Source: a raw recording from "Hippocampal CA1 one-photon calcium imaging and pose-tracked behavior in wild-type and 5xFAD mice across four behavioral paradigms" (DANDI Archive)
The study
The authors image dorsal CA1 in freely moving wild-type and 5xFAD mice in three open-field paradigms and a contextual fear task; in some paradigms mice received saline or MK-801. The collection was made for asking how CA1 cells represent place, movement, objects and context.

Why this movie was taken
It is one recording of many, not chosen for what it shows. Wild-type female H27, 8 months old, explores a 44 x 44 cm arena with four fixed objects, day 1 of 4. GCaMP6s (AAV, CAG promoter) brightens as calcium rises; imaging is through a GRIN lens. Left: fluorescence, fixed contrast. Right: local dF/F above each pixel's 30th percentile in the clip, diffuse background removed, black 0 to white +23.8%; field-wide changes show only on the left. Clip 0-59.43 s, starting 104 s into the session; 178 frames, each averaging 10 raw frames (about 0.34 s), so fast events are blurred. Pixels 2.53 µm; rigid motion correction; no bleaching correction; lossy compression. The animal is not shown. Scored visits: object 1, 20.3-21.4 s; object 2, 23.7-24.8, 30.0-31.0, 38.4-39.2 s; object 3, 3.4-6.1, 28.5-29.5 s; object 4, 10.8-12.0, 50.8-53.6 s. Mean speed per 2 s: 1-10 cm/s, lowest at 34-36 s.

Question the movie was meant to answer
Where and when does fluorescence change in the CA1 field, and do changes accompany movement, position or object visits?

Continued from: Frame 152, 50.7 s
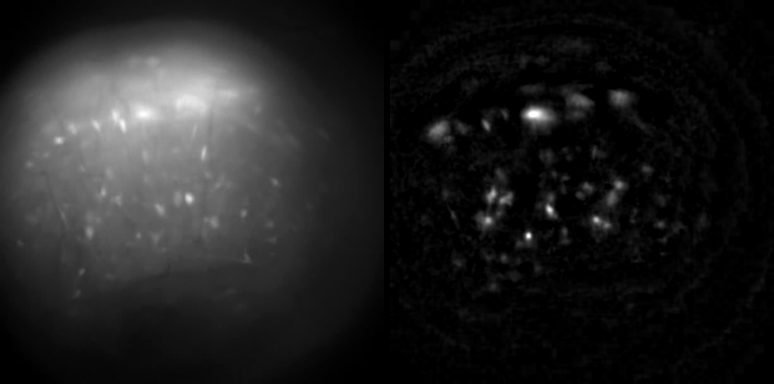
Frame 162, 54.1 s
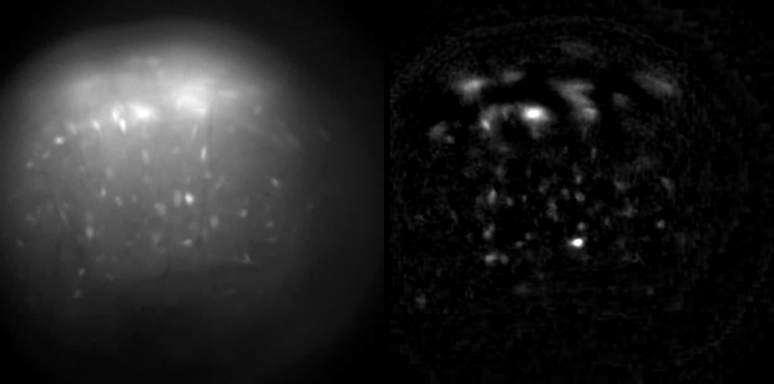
One CA1 cell builds its response while the mouse is at object 4 (50.8-53.6 s). This lower cell is faint at 51.4 s, clear at 51.7 s, little changed at 52.4 s, then near the display ceiling by 53.1 s and visible in raw fluorescence. The stepwise climb suggests a modest first burst followed by stronger firing. By 54.1 s its signal has shrunk, so calcium is probably clearing. Object, place or slowing could drive it, but the cell stayed at baseline during the shorter first visit to object 4 (10.8-12.0 s), so contact with that object is not enough.

Meanwhile the compact cell from 50.7 s and a mid-field cell above it fade from 51.7 s. A cell across the field also weakens after 51.7 s, so the visit does not hold one active set.

The band source keeps a steady raw level more than 6 s after its climb, before and throughout the visit, probably through continued firing. A short streak extending from it toward the mid-field may be a dendrite. One band patch strengthens as another fades, again suggesting separate sources.

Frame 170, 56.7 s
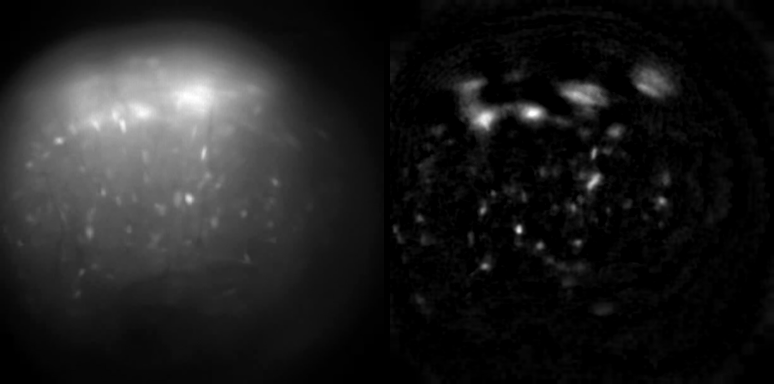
CA1 passes activity to new and returning cells after the mouse leaves object 4 (53.6 s), and no further visit is scored in the clip, so contact cannot explain these onsets. The lower cell that peaked during the visit declines steadily to about a third of its peak by 55.7 s, consistent with calcium clearance once its burst ended. A compact cell across mid-field is modest at 55.1 s, bright by 55.4-55.7 s, then eases; it is the cell that lit at 2.0 s, silent in between. Another near the vessel lights by 54.7-55.1 s and has largely faded by 56.7 s. Both look like brief bursts. An oblique, elongated source between mid-field and the band appears by 56.4 s and persists, faintly visible in raw fluorescence; it could be a dendrite or a tilted soma, with a focal shift possibly contributing.

The band's long-saturated source now shrinks and dims in raw fluorescence too, so its firing is probably slowing. A neighbour at the band's edge climbs from 54.4 s, and a distant end patch strengthens from 55.1 s, again suggesting separate sources. Leaving a place or changing movement remains possible.

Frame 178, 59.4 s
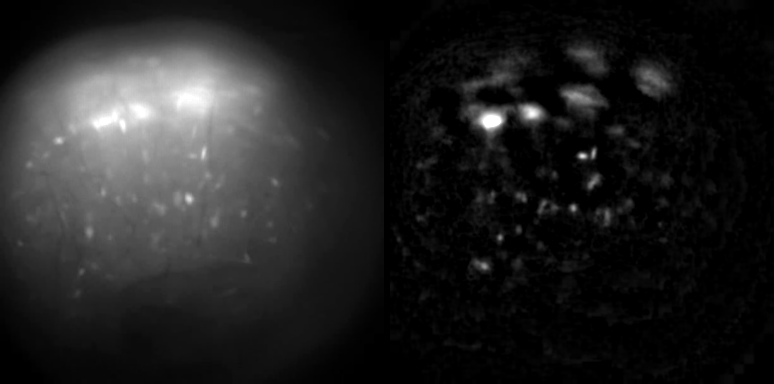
CA1 ends the clip as it began, with single cells switching on in sequence, and no contact has been scored since 53.6 s. A source at the band's edge, already bright at 56.7 s, climbs to the display ceiling by about 58 s and its raw signal is still rising at 59 s; a compact patch brightens in raw fluorescence too. Renewed or stronger firing by one or a few cells is likely, while its neighbour along the band eases slightly.

Between the band and mid-field, the compact cell that fired at 16.5 s lights again at 57.1 s, is strong by 57.4-57.8 s and eases by 59.4 s. The near-vessel cell from 55 s fires a second time at 57.8 s and fades somewhat faster, and the lower compact cell active at 56.7 s declines to a remnant, consistent with calcium clearance after brief bursts. The oblique source persists but weakens. Diffuse patches emerge deeper in the band, where late vessel sharpening suggests that focal drift contributes.

Across this minute, onsets occur with and without contact, and many cells return with no contact scored at one or both of their events, so object visits alone cannot explain them; testing place or movement requires repeated passes and tracked position.

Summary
CA1 works here as a sparse relay that reuses its cells: a few cells spike, calcium enters, GCaMP6s brightens within a frame or two, and most transients then fall to a third in about 1.5-3 s. Activity passed between cells throughout the minute. Single mid-field cells switched on in sequence from 0 to 3 s, and others joined, or flared again, during object 3's visit (3.4-6.1 s). Two cells below the band lit near 9 s, and brief bursts followed to 25 s. Another cell below the band climbed from 26 to 27.5 s, then declined over more than 15 s; a touching neighbour joined it by 33.9 s. The display ceiling made both look constant. New onsets were rare from 33 to 38 s, then handover resumed, with a mid-field cell at 45-46 s, a band source high from 47 to 55 s, a lower cell peaking at 53.1 s, and a band-edge source at 58-59.4 s. Band patches rose and fell separately, probably pooling out-of-focus cells. Focal drift probably added some faint, widespread changes.

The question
Partly. Compact cells across mid-field, and broader sources in the band, change on staggered schedules (compare 0.0, 9.1, 24.5, 38.3 and 59.4 s). Object visits do not raise the rate: of 124 rises detected at 114 compact sources below the band, 21 fell in the 11.7 s of visits, where 24 were expected by chance. The centre zone held 75 of them in 35.4 s, also about chance (74). Some onsets fall within visits (11.1-11.4, 24.2, 38.6-38.9, 51.4-52.7 s), but no shared burst marks contact, and the cell that built up at object 4 was silent on the earlier visit there. Speed is clearer in the diffuse signal: raw brightness of the whole field tended to follow speed (rank correlation of 2 s means 0.39 after removing the trend; 0.66 and 0.60 in two other wild-type mice of the dataset), and fell about a fifth in mid-field from 28.5 s to the slowest period. Counts of single-cell onsets followed speed only weakly (0.27, not beyond chance). One minute without coordinates cannot test place.

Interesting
1. Cells return. At least 25 of 91 active sources rose more than once at the same spot: the two cells of 9.1 s (the upper again at 33.9 s, the lower at 45 s), the 14.1 s cell (46 s), the 2.0 s cell (55 s), the 16.5 s cell (57 s). Around 45-46 s, the lower 9.1 s cell, the 14.1 s cell and a source at or beside the upper 9.1 s cell came on within about a second. Sure of location, unsure of cause: crossing the same place, a shared state, or chance. Test with position across all four days.

2. One cell declined far more slowly than the rest. It halved in about 8 s from 27.5 s, against about 1.8 s for AAV-expressed GCaMP6s in mouse cortex (PMC4177405). Tapering spiking, or strong calcium buffering by high sensor expression, could explain it. Sure of the decline, not the reason. Test with its decay on other days and histology for nuclear filling.

3. Field-wide brightness follows speed. Neuropil and speed-driven interneurons could contribute (in other work most parvalbumin and somatostatin interneurons of CA1 were more active at higher running speed, PMC10808551), but head motion, focus or blood flow could do the same. Moderately sure of the link. Test with a calcium-insensitive reference fluorophore.

4. Bright resting somata are usually near baseline. Two mid-field partners fired at different times (one at 2.4-6 s, the other at 15.8 s and 28-33 s), so sensor expression may set resting brightness more than firing does.

